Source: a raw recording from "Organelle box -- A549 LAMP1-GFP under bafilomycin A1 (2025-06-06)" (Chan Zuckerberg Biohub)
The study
Live, uninfected A549 human lung adenocarcinoma cells, endogenously GFP-tagged at LAMP1 (lysosome marker), were given bafilomycin A1 (5 or 50 nM), which blocks lysosomal acidification, or the vehicle DMSO, and imaged four times starting about 3 h or 20 h after treatment. There are nine fields per condition.

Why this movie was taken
It is one field of well 03 (50 nM bafilomycin A1, given 20 h before the first frame), one recording of a routine collection comparing dose and treatment time; it was not chosen for what it shows. Top left: LAMP1-GFP. Top right: brightfield, one plane. Bottom left: nuclear stain (DAPI channel). Bottom right: merge, GFP green and nuclear stain magenta. Spinning-disk confocal, 0.349 µm per pixel. Only 4 frames, at 20, 21.65, 22.65 and 23.65 h after treatment, so cells can move, divide or detach unseen between them. GFP is a maximum projection that may not span the cells' whole depth. Fluorescence is reduced in size, with fixed contrast and gamma 0.7; the brightest parts can saturate. Bleaching, drift and focus are uncorrected. Fields of one well may overlap and are not independent replicates.

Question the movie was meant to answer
What do the LAMP1-GFP signal, nuclei and cells look like from 20 to 23.65 h in 50 nM bafilomycin A1, and does anything change between frames?

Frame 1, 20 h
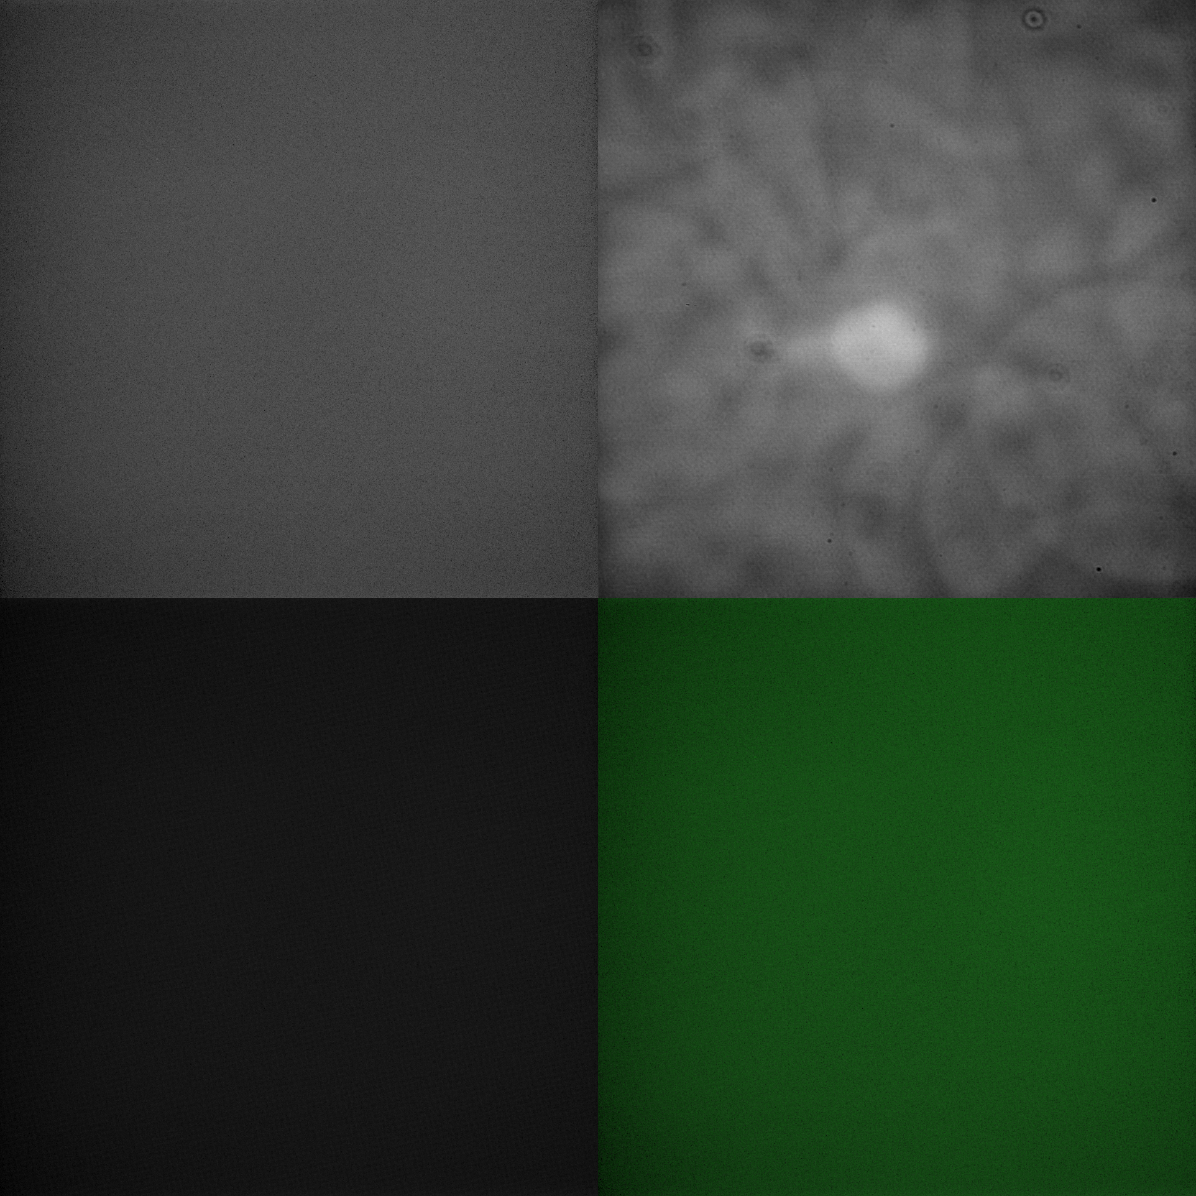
A549 cells are lung adenocarcinoma epithelial cells that normally spread as a flat, adherent layer. Their lysosomes carry LAMP1, a heavily glycosylated membrane protein that lines the limiting membrane, so the endogenous GFP tag should mark puncta gathered around the nucleus, as it does in a vehicle-treated field. The V-ATPase pumps protons into these compartments, and the low pH activates the hydrolases that digest endocytosed and autophagic cargo. Bafilomycin A1 binds the V-ATPase and stops the pump. In A549 cells, 200 nM cut the staining of acidic compartments by LysoTracker without by itself killing them (PMC4709927); in other cells the block stalls degradation and autophagic flux, can leave lysosomes enlarged, and can become toxic. This well tests 50 nM after 20 h.

The state of the lysosomes and nuclei cannot be read now: the LAMP1-GFP channel shows only a smooth haze and the nuclear channel no nuclei. The brightfield's broad, blurred patches suggest that cells are present but far from the focal plane, which would also erase puncta and nuclei from the fluorescence. The compact bright disc among them is not a rounded cell: a bright spot sits at the same place in other fields, vehicle included, so it belongs to the illumination. The missing signal is therefore not evidence that bafilomycin removed LAMP1 or killed the cells.

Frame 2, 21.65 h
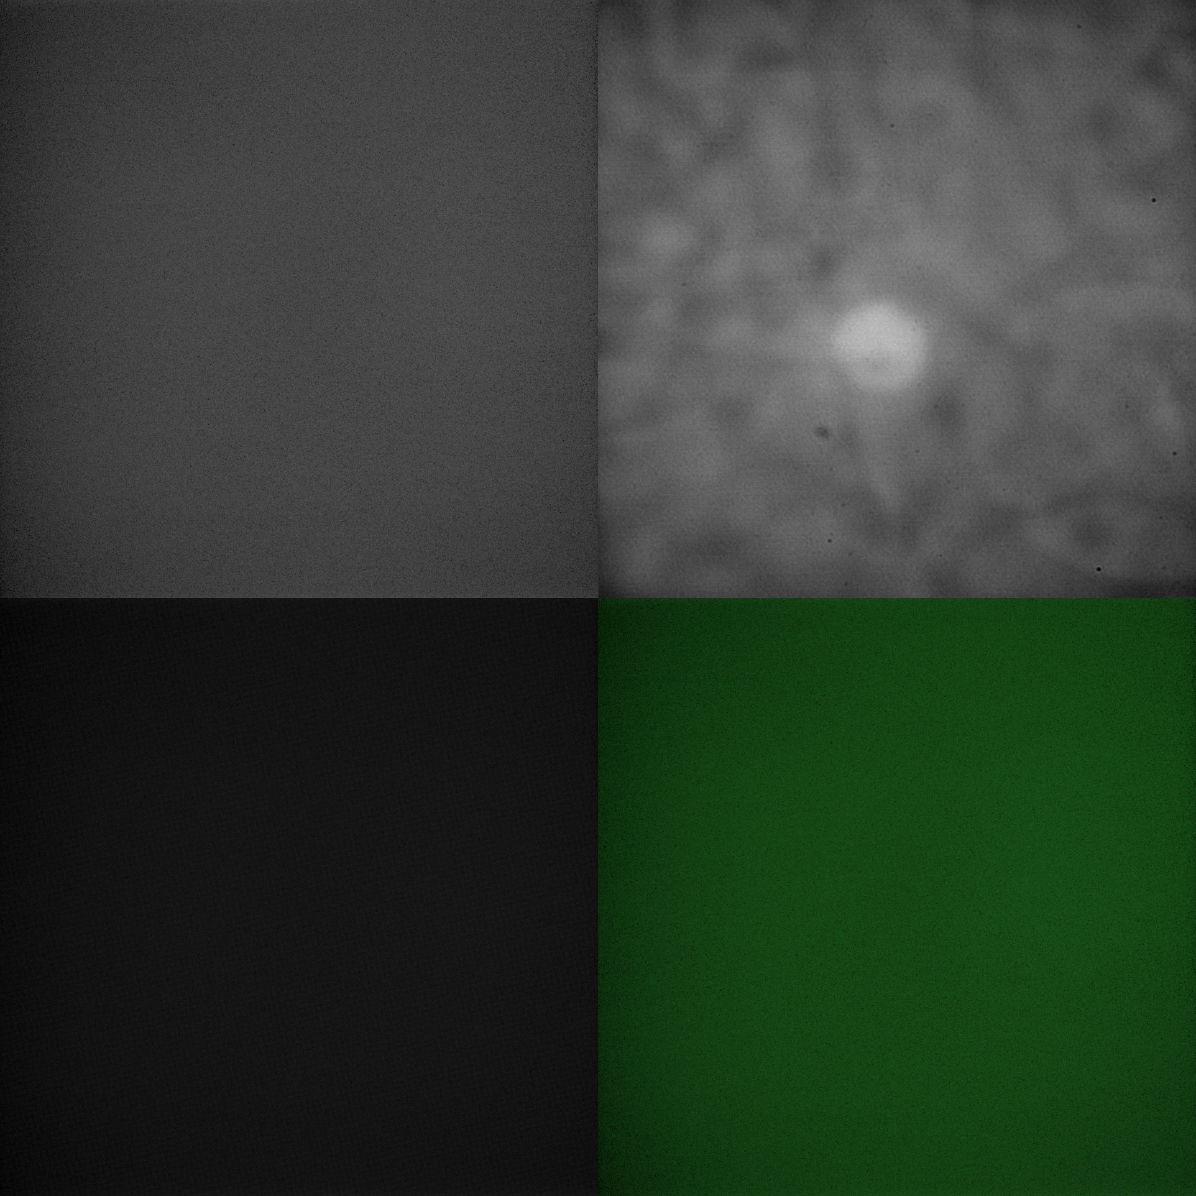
The A549 layer gives no readable lysosomal or nuclear response over these 1.65 h. LAMP1-GFP still resolves no puncta or rings, and the nuclear stain no nuclei. The haze falls by about 12% in the LAMP1-GFP channel and 10% in the nuclear channel, in a smooth gradient across the field with no cell-sized pattern. Two channels fading together fit a change in background, bleaching or illumination better than LAMP1 loss from individual cells.

The blurred brightfield patches have substantially rearranged, so cells may have crawled or changed shape, as live A549 cells do, but a focus shift or material moving in the medium could do the same. Small out-of-focus particles have gone or appeared elsewhere, probably debris drifting in the fluid.

The bright disc, an illumination feature, keeps its place and loses its side flare while its surroundings change; the flare may be light bent by whatever lay in its path, and its loss identifies no cell. Bafilomycin's effect on lysosomes or survival remains untested here.

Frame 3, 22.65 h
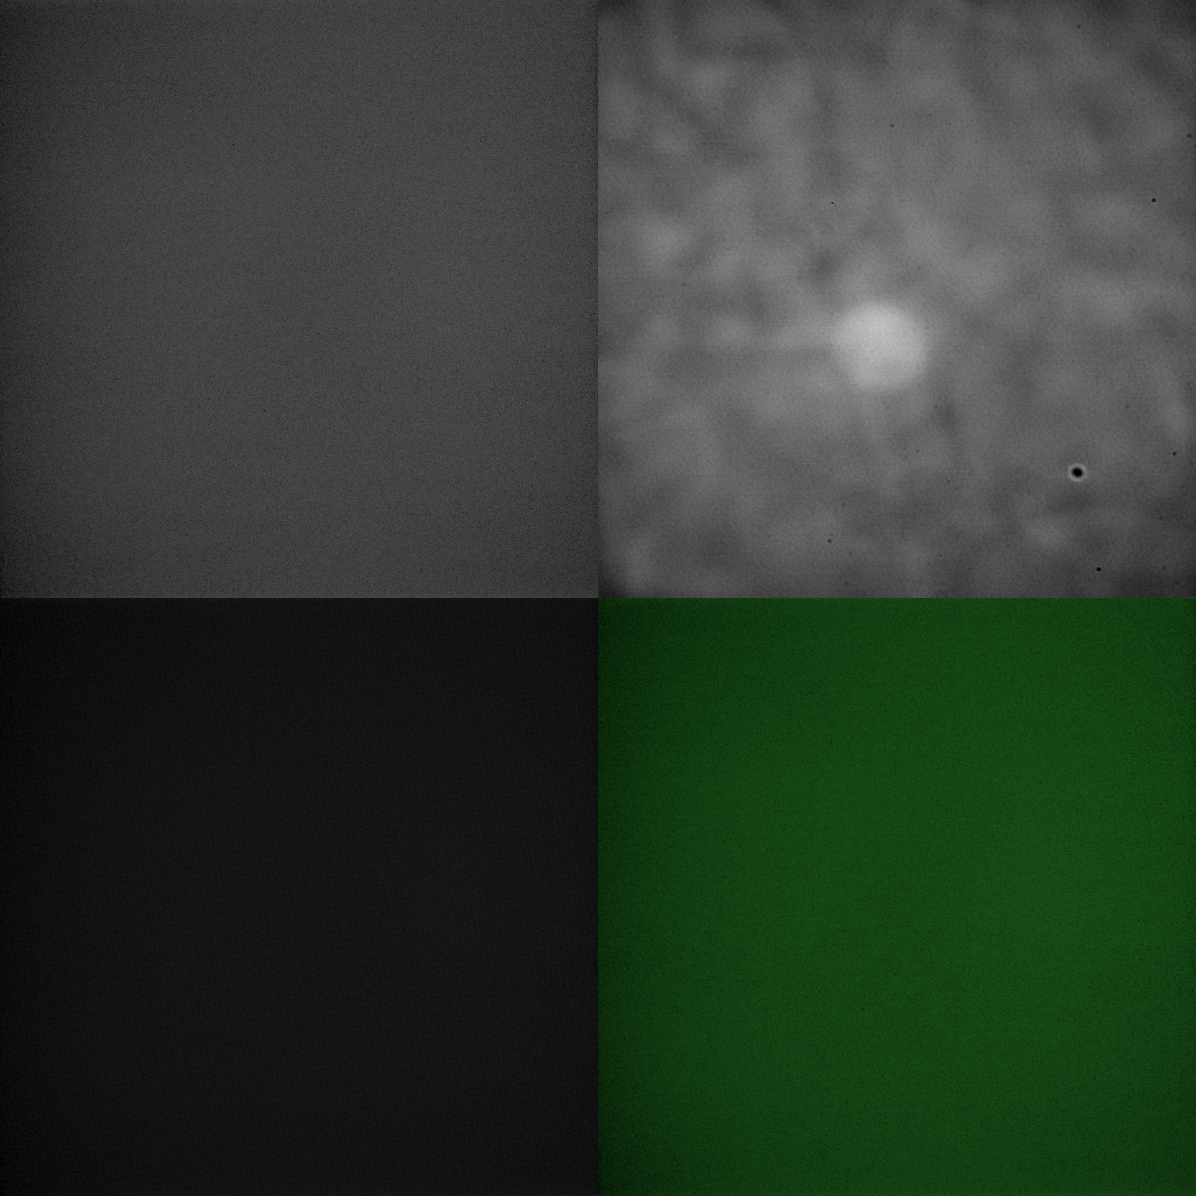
The A549 cells again give no readable lysosomal or nuclear response over this hour. LAMP1-GFP remains a smooth haze, about 3% dimmer, without puncta or rings, and the nuclear stain shows no nuclei, so swollen lysosomes, lost cells and a healthy layer would all look alike here.

A small dark particle with a crisp halo has appeared while everything cell-like stays blurred, and the earlier smudge near the bright disc has gone. The particle is probably debris, and its sharpness supports a focal plane away from the cells, in the medium or possibly in the immersion fluid below the dish.

Most of the blurred patches keep their places over this hour, including the dark one beside the disc, and change far less than in the previous, longer interval. They are not shared with other fields on this microscope, so fixed optical shading is unlikely; a defocused cell layer that slowly rearranges fits better. No cell can be followed through them, so they do not establish crawling, detachment or death.

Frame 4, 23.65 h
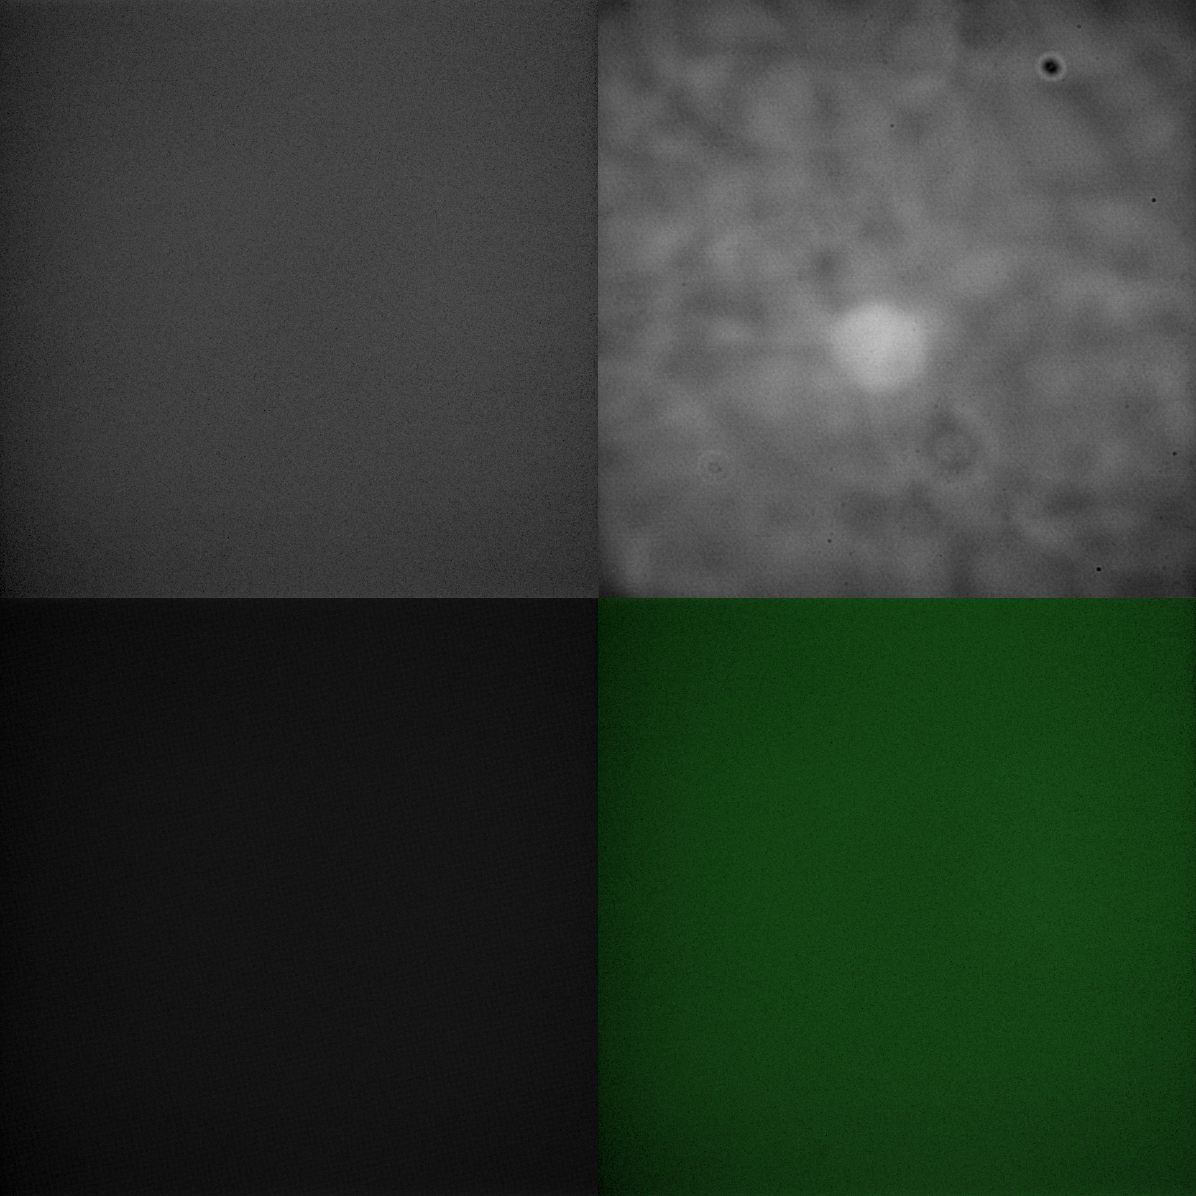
The A549 cells end the series without a readable response to bafilomycin. At 23.65 h LAMP1-GFP still resolves no lysosomal puncta or rings, and the nuclear stain shows no nuclei. The haze in the LAMP1-GFP channel is about 6% dimmer, by up to 15% toward one corner and hardly at all toward the opposite one. The nuclear channel falls by about 4%, and no cell-sized pattern appears, so this gradient points to background or illumination rather than to LAMP1 turnover in cells.

The crisp particle has left its place; a similar one now lies about 140 µm away, and two faint ringed smudges have appeared. Whether one particle moved or another arrived cannot be told, but loose debris in fluid fits better than crawling cells.

The blurred patches again mostly keep their places, including the dark one beside the bright disc, as a defocused layer of slowly moving cells would. Without outlines or nuclei they cannot be counted as cells. Lysosomal swelling, LAMP1 level and survival at 50 nM therefore have to be read in other fields, in focus.

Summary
A549 cells digest endocytic and autophagic cargo in lysosomes that the V-ATPase acidifies and that LAMP1 lines. Bafilomycin A1 blocks the V-ATPase; in A549 cells 200 nM reduced LysoTracker staining without by itself causing death (PMC4709927), and in other cells degradation stalls and undigested cargo can accumulate. Here the cells had been in 50 nM for 20 h at the start, so any early response was already past.

The movie shows none of this physiology. From 20 to 23.65 h, LAMP1-GFP resolves no puncta or rings and the nuclear stain no nuclei. The haze falls by about 20% in the LAMP1-GFP channel and 18% in the nuclear channel, mostly between 20 and 21.65 h, in smooth gradients with no cell-sized pattern. The broad brightfield patches change most over that first, longest interval and then mostly hold their places, but no cell outline can be followed. Small particles come and go, crisp at 22.65 and 23.65 h, while everything cell-like stays blurred. The bright disc is illumination: a bright spot lies at the same place in other fields, vehicle included. Cells are probably present but well outside the focal plane.

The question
This field does not show the cells' response to bafilomycin. None of the four frames shows LAMP1-positive lysosomes, nuclei or identifiable cells, so lysosome size, number, position and LAMP1 level, nuclear shape, cell number and survival cannot be judged. What changes is the haze, which dims in both fluorescence channels, the blurred patches, mainly before 21.65 h, and the particles; none can be assigned to a cell. Lost focus is the leading explanation. Three other fields of this well, in focus at the same times, hold attached, spread cells with about 33 to 44 nuclei in every frame, so a bare or detached layer is unlikely here, though not excluded.

Those fields also show what was missed. At 20 h, LAMP1-GFP outlines the cell surface and fills the cell diffusely, with scattered puncta, whereas the one vehicle field examined has dense perinuclear clusters. Detected puncta fade over the four frames in vehicle as well as drug, so fading alone is not a bafilomycin effect.

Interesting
In the focused fields of this well, LAMP1 seems shifted from perinuclear clusters toward the cell surface and a diffuse pool. Blocked acidification may disturb LAMP1 sorting or recycling, or drive lysosomes to fuse with the plasma membrane. Confidence is moderate for the pattern, with only one vehicle field, and low for the cause; surface LAMP1 staining without permeabilization, in all nine fields per condition, would test it.

The blurred patches lose about half their similarity from 20 to 21.65 h and keep most of it over each later hour. Focused fields of this well, blurred to a similar scale, mostly settle in the same way, so a defocused layer of slowly crawling cells is plausible. Confidence is low, because a focus change could do the same; refocused brightfield every few minutes would test it.

The haze is about three times as bright as the cell-free gaps in focused fields. It could be defocused cellular GFP, or fluorescent medium if the focal plane lies above the cells. The nuclear-channel haze falls while stained nuclei brighten in the focused fields of this well, so I favour background over LAMP1 turnover, with moderate confidence. Cell-free medium and untagged A549 cells, imaged at a series of heights, would show the source.

